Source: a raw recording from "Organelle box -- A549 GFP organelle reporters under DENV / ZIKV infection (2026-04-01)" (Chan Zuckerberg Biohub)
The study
Live A549 human lung adenocarcinoma cells, each well carrying one GFP-tagged organelle marker (SEC61B, TOMM20, EEA1 or CLTA), were imaged in 3D on a spinning-disk confocal, uninfected or after dengue or Zika virus was added. The collection allows organelles to be compared across conditions over time.

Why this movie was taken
It is one of 17 dengue fields with the EEA1 marker (wells C3, C4); this one is from well C4. There are also 17 Zika and 16 uninfected fields. Left panel: GFP-tagged EEA1, a marker for early endosomes, as a maximum projection that may not span the whole cell depth, shown with gamma 0.7 and fixed contrast; the brightest parts can saturate. Right panel: label-free phase of the same field, one plane. Four frames, at 0, 6, 12 and 18 h after the first; filming began a few hours after virus was added, exact delay and dose not given. Scale 0.352 µm per pixel. No channel shows which cells are infected. Cells can move, divide or detach unseen between frames; bleaching, drift and focus are uncorrected. The field was not chosen for what it shows and may be uneventful.

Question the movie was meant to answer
Do the EEA1-GFP signal, and the cells' number, shape and position, change over 18 h in a dengue-exposed well, and if so, how?

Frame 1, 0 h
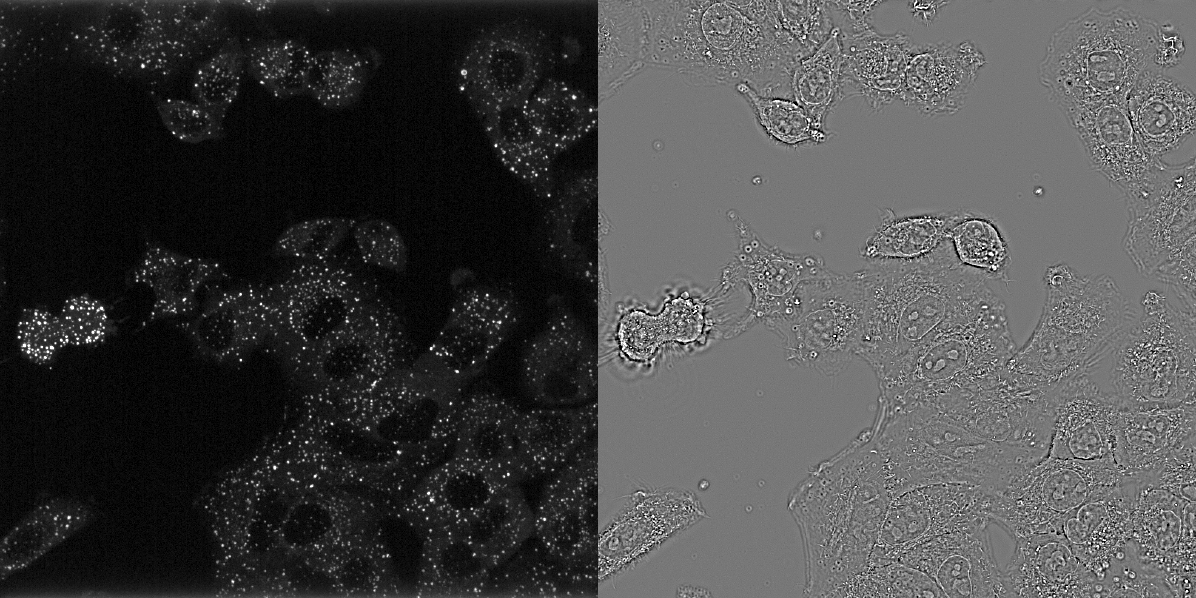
These A549 lung epithelial cells carry GFP on EEA1, a tether that Rab5 and the lipid PI3P recruit to early endosomes, where it helps incoming vesicles dock and fuse before cargo is recycled or sent toward lysosomes. In other work, dengue enters largely by clathrin-mediated endocytosis and releases its genome from acidified endosomes, then replicates on ER membranes. The series asks whether the endosomes or the cells themselves change over 18 h. Virus was added hours ago, so much of the first entry may already be over.

The cells are mostly healthy-looking and spread, forming islands with open space around them. Their early endosomes are discrete puncta scattered through the cytoplasm, over a faint haze that is probably unbound EEA1; nuclei appear as dark gaps, with nucleoli clear in phase. At the island's tip, two rounded cells joined at a waist, with ruffled edges and thin fibres reaching toward their neighbour, are probably finishing cytokinesis, although a dying, blebbing pair is possible. Their endosomes look brighter and denser, partly because a projection stacks more of a tall cell's depth. Two compact, touching cells above the island may be recent daughters. Nothing here identifies an infected cell.

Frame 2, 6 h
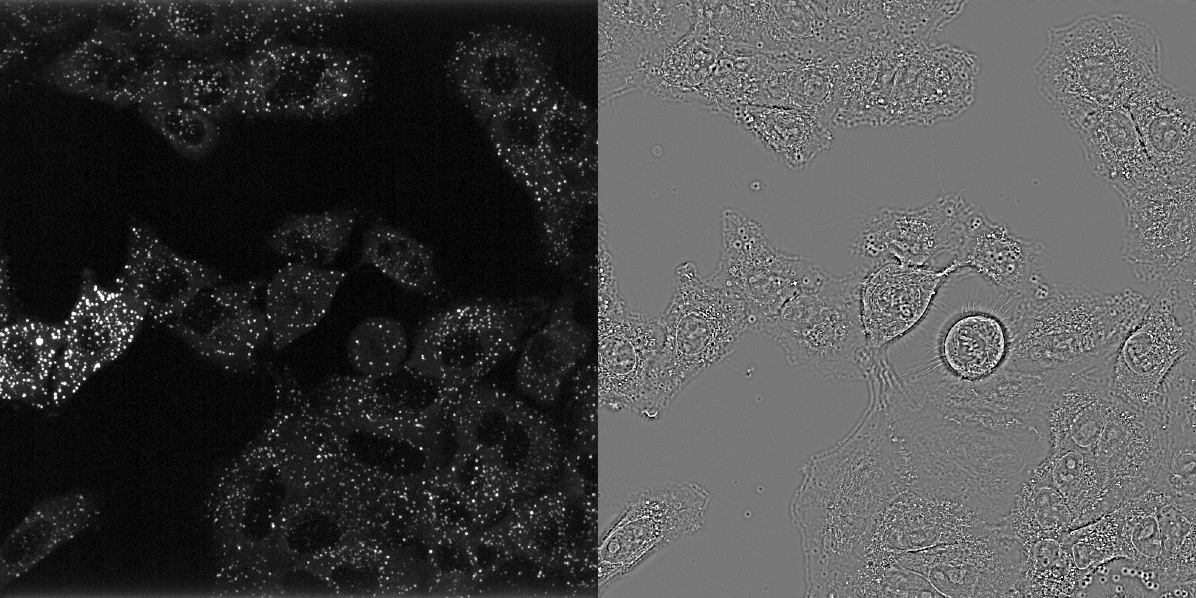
The pair at the island's tip has completed division: the waisted, rounded cells are now two flat, adherent cells with their own nuclei and a gap between them, pressed against the neighbour and covering about three times their former area. That makes the dying-pair alternative unlikely. Their early endosomes stay far brighter than the neighbours' even though the cells have flattened, and the EEA1 haze between puncta is also higher, so cell height alone does not explain it. These sisters probably inherited high EEA1-GFP expression; a few puncta are large, perhaps from endosome fusion or clustering.

Inside the island, a cell has rounded, very probably for mitosis: a smooth sphere on radial fibres, with coarse central bars in phase that look like condensed chromosomes. It shows only about 17 EEA1 puncta over a cytosolic haze, where flat cells here showed 50 to 80 at 0 h; the remaining puncta are as bright as those of flat cells, so endosomes have become fewer rather than dimmer. Its neighbour has contracted too, and EEA1 haze now nearly fills its nuclear gap, so it may also be entering mitosis. A gap has opened around both. The two compact cells above have spread, as daughters would. Cycling and spreading, rather than any evident dengue effect, dominate this interval.

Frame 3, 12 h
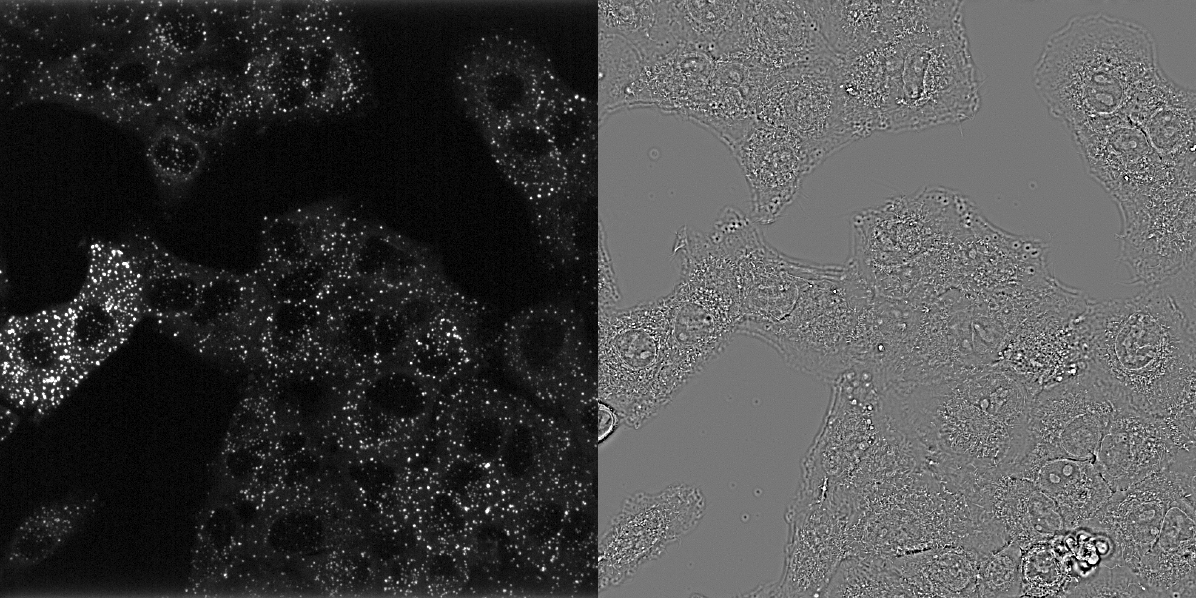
The cells have re-spread and rejoined, turning the loosened middle of the island into a continuous sheet. The rounded cell and its contracted neighbour are gone from their places; flat cells with clear nuclei fill the gap. That fits mitotic cells finishing division and their daughters spreading, though any division fell between frames and the parentage cannot be traced. Spreading lamellae probably closed the space. The upper island's tip cell has pushed out a narrow lamella by about 20 µm, and it now touches the edge of the cells linking the sisters to this island.

The two sisters have pressed together, and their early endosomes remain much brighter than those of the cells beside them, which supports a lasting difference in EEA1-GFP level. The single largest round punctum is no longer evident, so that endosome or cluster did not persist. Elsewhere, EEA1 still marks many scattered endosomes, without general collapse around nuclei. One sheet cell is an exception: it has coarse granules in phase and relatively bright EEA1 puncta gathered around its nucleus, as a stressed cell might.

A grape-like cluster low in the sheet, almost without EEA1 puncta, probably marks a blebbing, dying cell or its remains. A rounded cell beside the sisters, cut by the field's edge, could be mitotic or dying. Nothing ties either to dengue.

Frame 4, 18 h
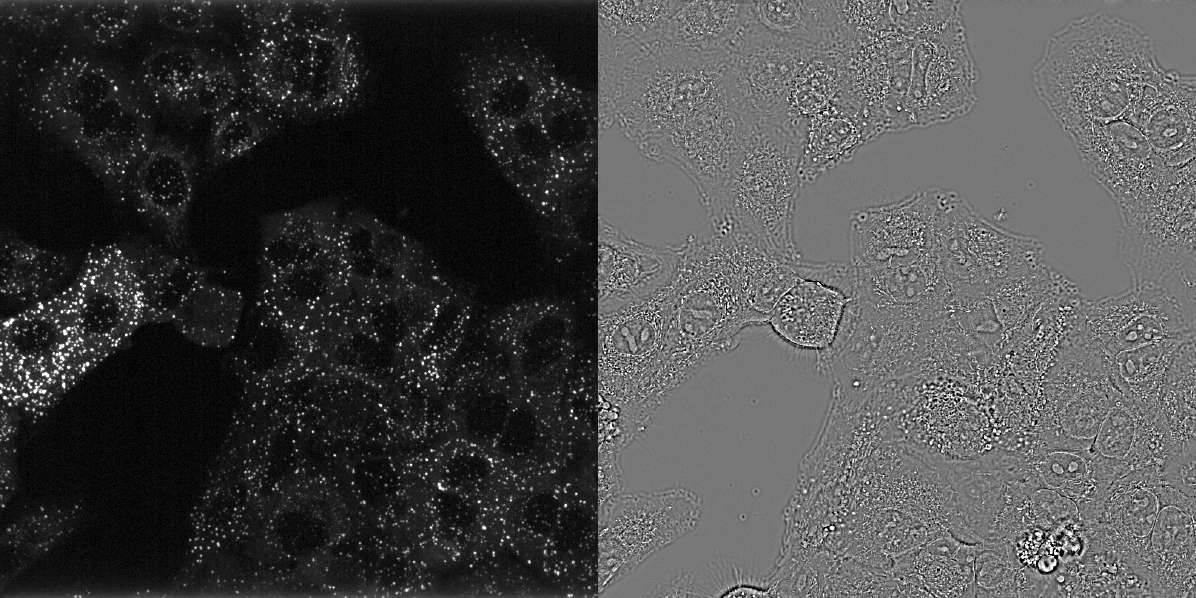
One of the cells bridging the bright sisters and the main island has probably rounded for mitosis. At 12 h the bridge held two flat cells with dark nuclear gaps; now one is compact, sharp-edged in phase and trailing fine retraction fibres. EEA1 haze fills its former nuclear gap, as expected if the nuclear envelope has broken down, though cytoplasm stacked over a nucleus could look similar. Its endosomes are few, about 19, but about as bright as those of the flat bridging cells at 12 h, repeating the pattern of the rounded cell at 6 h. Another rounded, fibre-anchored cell is cut by the field's lower edge; it may have rounded there or moved in.

The upper island's tip cell, already touching the bridge, has followed its lamella: its nucleus has moved closer and the contact has broadened. Coarse granules in phase now mark several cells. One in the sheet has no matching EEA1 enrichment, while the narrow cell beside it, probably the granular cell of 12 h, still has bright clustered puncta; two cells in the upper island are granular too. Stress, lipid or infection are all possible, and similar granular cells occur in uninfected fields. The grape-like remains persist, and knobbly, bleb-like material has replaced the rounded cell beside the sisters, which may have died.

The sisters stay bright, and endosomes elsewhere remain dispersed. Over 18 h, division and migration dominate, with no evident shared EEA1 response; without an infection marker, a subtle dengue effect cannot be excluded.

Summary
EEA1, recruited by Rab5 and PI3P, tethers vesicles that fuse with early endosomes, so its puncta report where incoming cargo is sorted. In most of these A549 cells the endosomes stayed small and scattered around the nuclei for 18 h, while the cells themselves rearranged substantially. At 0 h a waisted, rounded pair was probably finishing cytokinesis; by 6 h its products were two flat cells, both with unusually bright EEA1 puncta, which persisted to 18 h. At 6 h one cell had rounded, very probably for mitosis, and its neighbour had contracted, perhaps also entering mitosis, opening a gap inside the island. By 12 h flat, nucleated cells filled that gap, the upper island's tip had touched the bridge between the sisters and the main island, and a grape-like cluster, probably a dying cell, had appeared in the sheet. By 18 h a bridging cell had rounded, the tip contact had broadened and several cells were coarsely granular. Division and spreading thus explain most of the change.

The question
The movie answers partly. Cell shape and position clearly changed: the pair separated and flattened (0 to 6 h), the island loosened (by 6 h) and rejoined (by 12 h), the upper island reached the bridge (by 12 h), and cell cover rose from about 68% to 82% of the field. Division probably added cells, but entries, exits and unseen divisions prevent a reliable net count. Outside the bright sisters, EEA1 puncta numbered about 46, 50, 53 and 51 per 1000 µm² of cell-covered area at 0, 6, 12 and 18 h, and their median brightness stayed level, so there was no shared brightening, and no general perinuclear collapse was evident. EEA1 changed only in individual cells, notably rounded ones with few puncta. Three uninfected fields also filled in, with level puncta brightness and 50 to 72 puncta per 1000 µm²; their densities rose as cover increased, so the small difference cannot be assigned to virus. Whether dengue caused anything is not answered: there is no infection marker or pre-virus frame, and a few fields cannot exclude a subtle effect.

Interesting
1. Rounded cells show few EEA1 puncta, of ordinary brightness, over a cytosolic haze: about 17 and 19 at 6 and 18 h, against 50 to 80 in flat cells at 0 h. A rounded, probably mitotic cell in an uninfected field looks the same, so virus is not needed. EEA1 may leave endosomes in mitosis: other work reports that CDK1 phosphorylates and inhibits the PI3P kinase VPS34 and that PI3P falls [PMC7282624], and blocking VPS34 strips EEA1 from endosomes within minutes [PMC8946653]. Moderate confidence, because limited projection depth could hide endosomes, and the 0 h pair, later in division, was full of puncta. Test with full-depth imaging every few minutes, a chromatin marker and a PI3P probe.

2. The sisters' endosomes stayed brighter than their neighbours' through 18 h, and their haze was higher too. This probably reflects inherited EEA1-GFP expression, which could itself enlarge endosomes. The difference is clear, but its size is not, because many of these puncta saturate. Test by lineage tracking, comparing GFP with total EEA1 and with Rab5-labelled endosome size.

3. Several cells are coarsely granular in phase by 18 h; one has bright clustered EEA1 puncta at 12 and 18 h, while its neighbour shows no enrichment. The granules could be lipid droplets, lysosomes, stress vacuoles or infection-related changes. Low confidence in any of these, and uninfected fields contain similar cells. Test by staining lipid, LAMP1 and dengue NS3 or double-stranded RNA, alongside uninfected wells.

